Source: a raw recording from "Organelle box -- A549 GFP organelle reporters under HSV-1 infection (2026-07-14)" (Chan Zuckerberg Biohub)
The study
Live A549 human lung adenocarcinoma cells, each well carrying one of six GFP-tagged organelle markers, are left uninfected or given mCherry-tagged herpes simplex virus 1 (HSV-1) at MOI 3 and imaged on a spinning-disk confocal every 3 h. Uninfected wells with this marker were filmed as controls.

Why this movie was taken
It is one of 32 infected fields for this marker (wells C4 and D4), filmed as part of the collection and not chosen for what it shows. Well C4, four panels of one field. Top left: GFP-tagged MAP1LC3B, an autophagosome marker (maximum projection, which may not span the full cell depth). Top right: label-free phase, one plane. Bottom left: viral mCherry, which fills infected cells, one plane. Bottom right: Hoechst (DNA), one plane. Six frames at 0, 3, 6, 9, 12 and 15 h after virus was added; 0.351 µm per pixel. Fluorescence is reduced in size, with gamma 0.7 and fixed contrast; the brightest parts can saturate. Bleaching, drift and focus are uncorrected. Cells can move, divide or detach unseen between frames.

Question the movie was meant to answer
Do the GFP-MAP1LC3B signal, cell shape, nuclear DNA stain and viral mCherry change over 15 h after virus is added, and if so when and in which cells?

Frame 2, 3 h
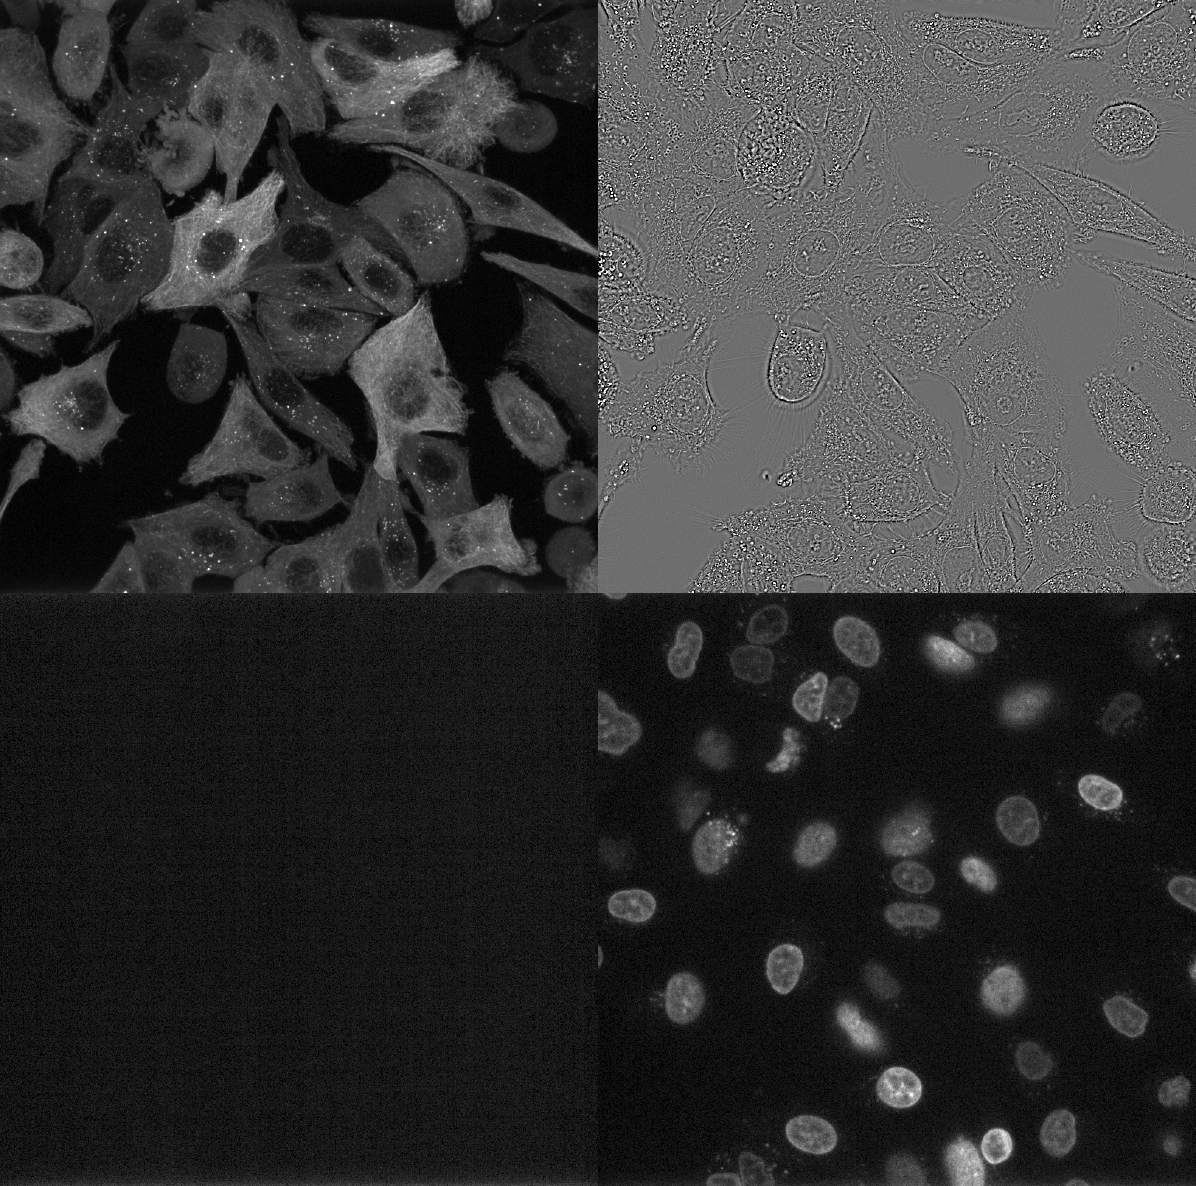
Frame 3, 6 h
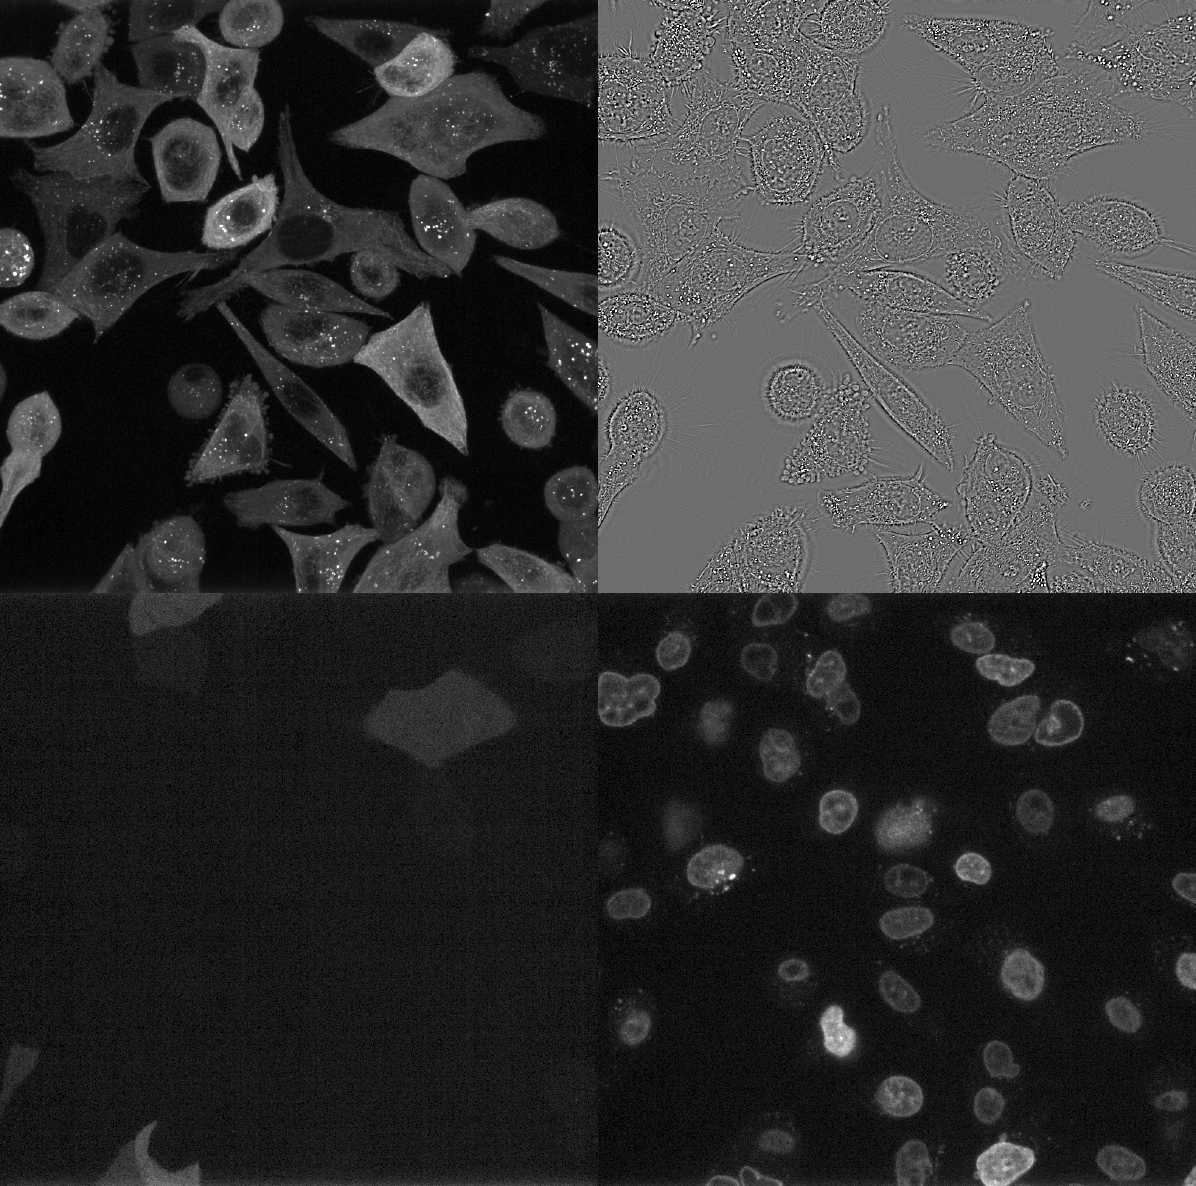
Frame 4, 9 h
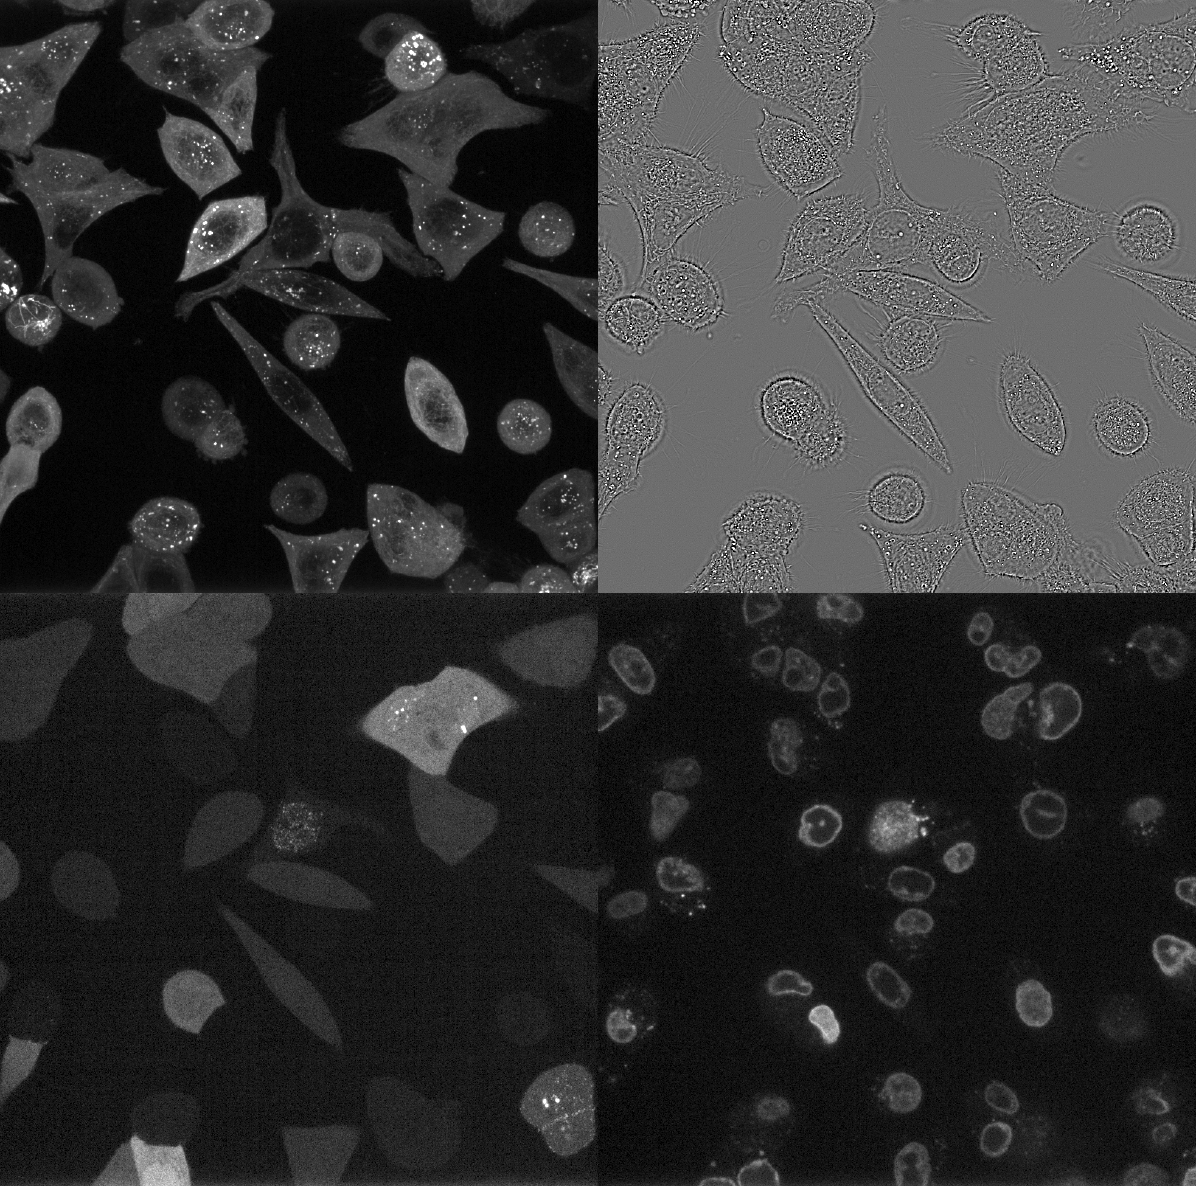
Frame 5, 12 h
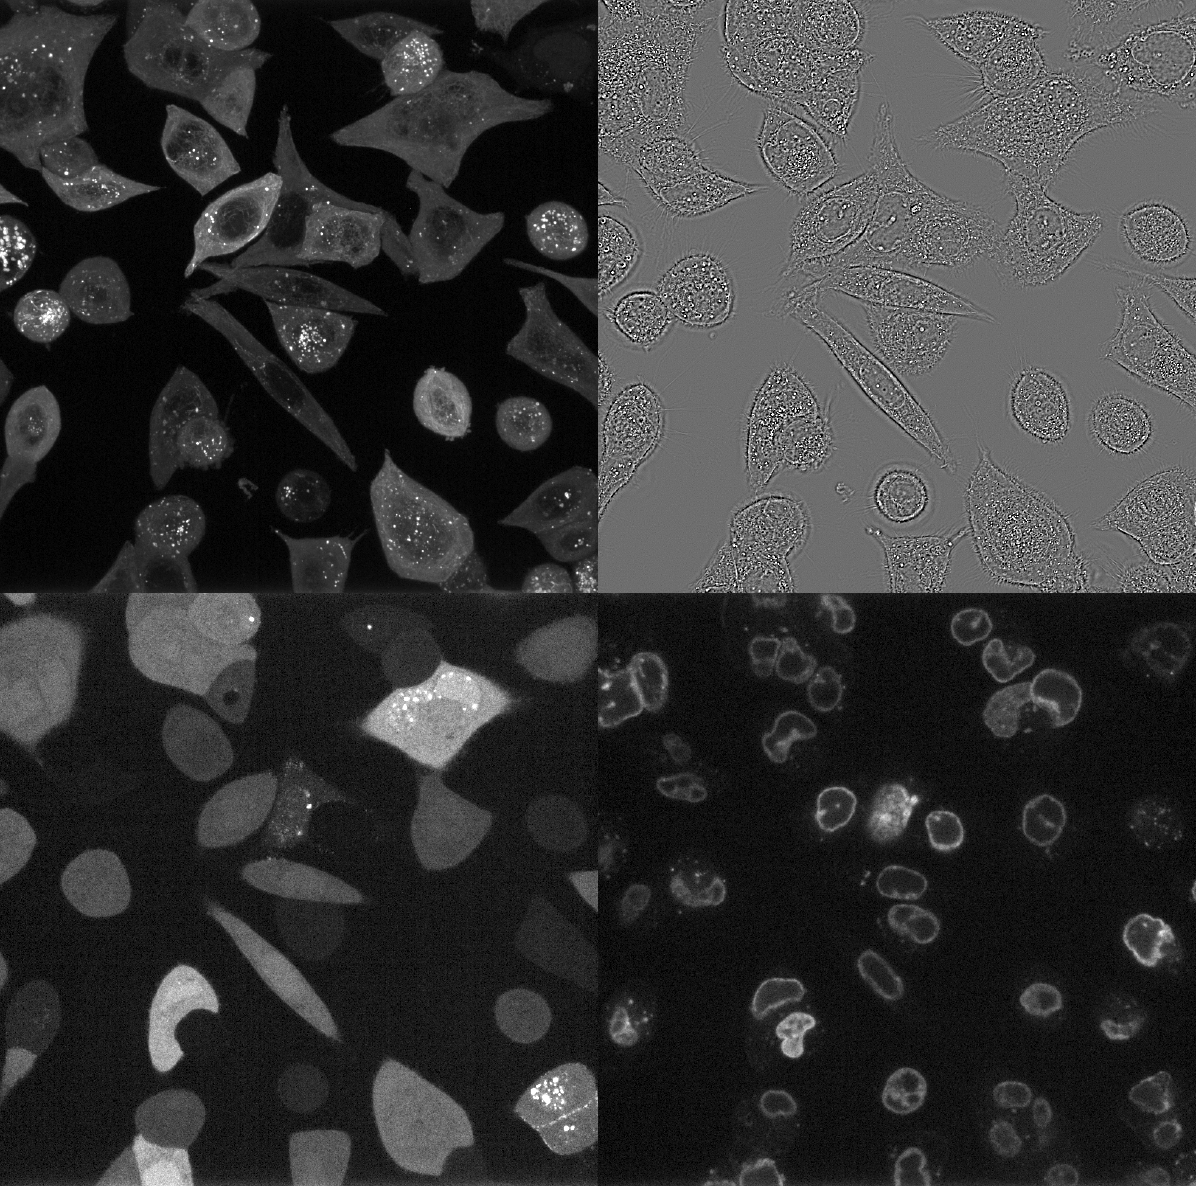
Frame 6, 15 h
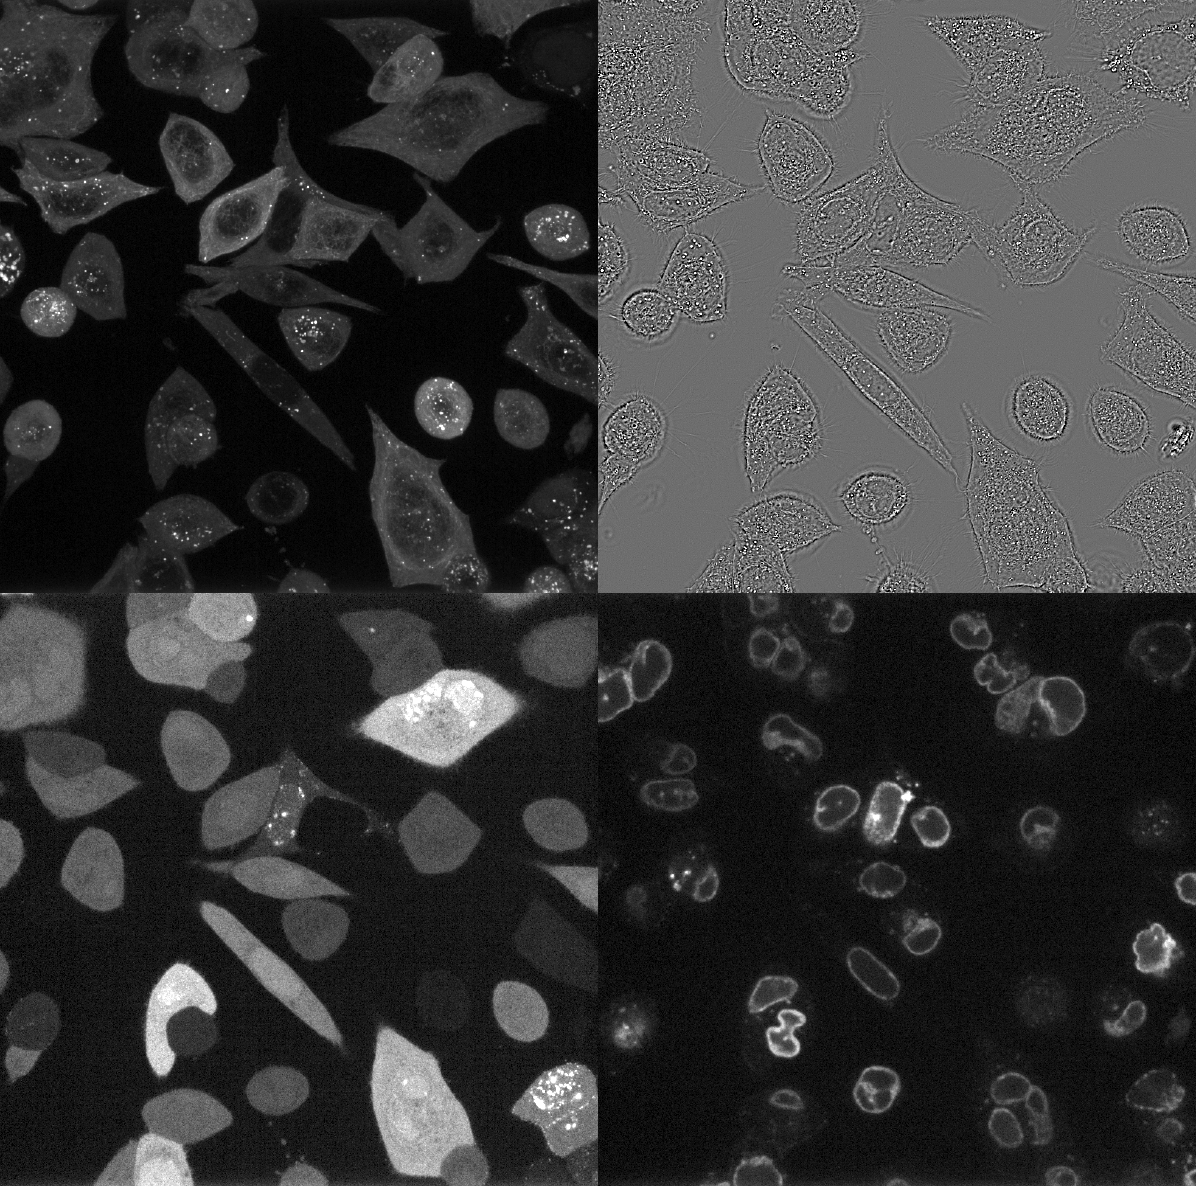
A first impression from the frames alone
Cells contract before viral mCherry is detectable, and some re-spread as it rises. Seen: cells narrow or round from 3 h. By 6 h cover is about half the field while only a handful are weakly mCherry-positive. The low-LC3B cell is contracted at 3 h, barely positive at 6 h and clearly positive at 9 h, then re-spreads by 12 h as one of the brightest cells. Known: uninfected wells on the same schedule gain cover, and HSV-1-induced rounding is usually described as a progressive cytopathic effect. Inference: an early, partly reversible loss of adhesion (entry signalling, tegument proteins, immediate-early genes or an inoculum component) may be separate from late rounding, and late viral or host factors may restore adhesion in the same cell.

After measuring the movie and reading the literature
Infected layers shrink early; one cell partly re-spreads
In all four filmed fields of lung cells given herpes simplex virus, the cell layer lost between a quarter and nearly a half of its covered area by 6 hours, while the virus's red marker was still undetectable in most cell area, and one cell that could be followed throughout later spread again to about a third of its starting size as its marker brightened.

The tests that would settle cause are missing: there is no mock-supernatant or UV-inactivated arm, no mutant or inhibitor, no adhesion marker, and only one frame every 3 h. What follows is description plus inference.

Layers given HSV-1 pull in early in 4 of 4 fields (two wells). In the main field GFP cover falls from 0.81 to 0.52 by 6 h and 0.43 by 9 h, and one-plane phase cover from 0.91 to 0.63, so neither bleaching nor the projection makes it. Nuclear objects stay at 44 to 42, so cells shrink rather than leave. At 6 h only 9% of cell area is detectably mCherry-positive; by 15 h 84% is. Two of two uninfected fields gain cover on the same schedule. Single-cell watershed data are mixed: many cells shrink at 3-6 h but 40% of linked cells in the main field enlarge, and two other infected fields show no median shrinkage by 3 h.

Re-spreading rests on one cell. The low-LC3B cell goes from 1746 to 469 µm² by 3 h with no detectable mCherry, and to a circle of 288 µm² at 6 h, weakly positive. Phase at 3 h shows fibres that look like retraction fibres. From 9 to 12 h its mCherry outline grows from 342 to 473 µm², and the GFP area of the cell with its neighbour also grows, then slips back by 15 h. Recovery is about a third of the starting size at most. A neighbour's bilobed nucleus supports identity. The second named cell becomes angular by 9 h but its area then falls, 759 to 659 µm².

Across the layer there is no robust recovery: GFP cover changes by -0.03 to +0.01 from 9 to 15 h in the four fields. Cells above 1.2 outnumber those below 0.8 at 9-12 h in each field, so modest re-spreading in a minority is possible. Fusion or overlap contributes: the bright expanding lower-right cell appears to go from two to three nuclei.

I favour early cytopathic contraction ahead of a slow reporter, at about 70%; an inoculum effect remains open. 'Before mCherry' is a detection limit, not proof of timing before viral genes. Entry, tegument, immediate-early and late factors, and pUL7-pUL51, are all untested here.

The nearest paper that I opened is on vaccinia, which contracts cells within hours and lets them re-spread through F11 and RhoC (PMC5425256). HSV-1 rounding is described later (PMC7948757; PMC6249643), and the latter found no HSV-1 volume oscillation. What is left as new is small: the timing in A549 cells and one HSV-1 cell that contracts and partly re-spreads. Older closed literature on HSV rounding was not searchable.

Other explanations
1. Inoculum or medium effect (stock supernatant, cytokines, medium change). For: broad, starts by 3 h; controls were only uninfected, not mock-treated. Against: cover keeps falling to 9 h and does not recover across the layer. About 20-25%; undecided.
2. Ordinary progressive cytopathic effect with a lagging reporter and no distinct early phase. Fits the timing; 3 h sampling and the black point cannot separate it from the best explanation. It counts against calling early and late rounding separate.
3. Light or imaging stress. Against: controls filmed on the same schedule gain cover. Under 5%.
4. Bleaching, GFP threshold or focus. Against: phase cover falls in parallel and outlines visibly contract. Under 3%.
5. Cell loss. Against: nuclear objects 44 to 42. Minor.
6. For the re-spread, a replacement cell. Against: low-LC3B cell and neighbour with bilobed nucleus traceable; but 3 h gaps. Under 10% for the crescent.
7. For the re-spread, fusion or overlap. For: the large lower-right cell appears to go from two to three nuclei, and field_D_4_13 holds a multinucleate mass. Against, for the crescent: one nucleus throughout. The crescent may also partly be a cell deforming round its neighbour.

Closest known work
Nearest: PMC5425256 (opened, passages). Vaccinia virus contracts HeLa cells within the first hours, maximal at about 3 h 40 min, then cells re-spread; contraction needs viral F11 and RhoC-ROCK, and re-spreading tracks loss of F11. Same: early contraction then re-spread. Differs: poxvirus, mechanism tested, re-spread quantified; here 1 followed HSV-1 cell, no mechanism.
PMC6249643 (opened, passages): HSV-1-GFP in HeLa at MOI 10, CPE from 8-10 h; volume oscillation seen with vaccinia but not HSV-1. Differs: later onset, and evidence against a contract-and-recover cycle for HSV-1, though volume is not spread area.
PMC7948757 (opened, passages): dual-reporter HSV-1; rounding usually starts at stage 3 (gC expressed), stress-fibre change from stage 2. Differs: rounding follows reporter expression.
PMC5215335 (opened, passages): pUL7-pUL51 stabilises focal adhesions; mutants round faster. Same theme; shows maintenance of adhesion, not recovery.
PMC7289601 (opened, passages): pUL7:pUL51 at focal adhesions for HSV-1.
PMC8500954 (opened, passages): HSV-1 raises RhoA activity and contractility in trabecular meshwork cells.
PMC13431605 (abstract only): US3 and F-actin remodelling.
Left as new: timing of layer contraction relative to reporter in A549, and one HSV-1 cell that contracts then partly re-spreads.

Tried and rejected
GFP connected components for single cells: merged at 0-3 h (37085 µm²); replaced by hand outlines at 0-6 h and mCherry outlines at 9-15 h. These differ in method: GFP is a projection, mCherry one plane, and the crescent is partly hidden by its neighbour, so the 6-to-9 h step (288 to 342 µm²) is not interpreted. At 6 h the GFP component (284) and hand outline (288) agree.
Watershed tracking: noisy, with 16-53% of control cells below 0.8 per interval; used only as support. mCherry pairs at 9 and 15 h: split and merge errors (for example 196 to 1669 µm²), so 13 of 33 is not a rate. mCherry cut of +3 levels gave about 0.63 positive at 0 h, pure noise; discarded. Other control fields and the remaining infected fields were not opened.
Artefacts: a GFP maximum projection could change apparent area when a cell rounds, but one-plane phase shows the same loss. One-plane mCherry and the black point can hide weak early signal, so absence of mCherry is only absence of detection. Saturated GFP pixels are below 0.2%.

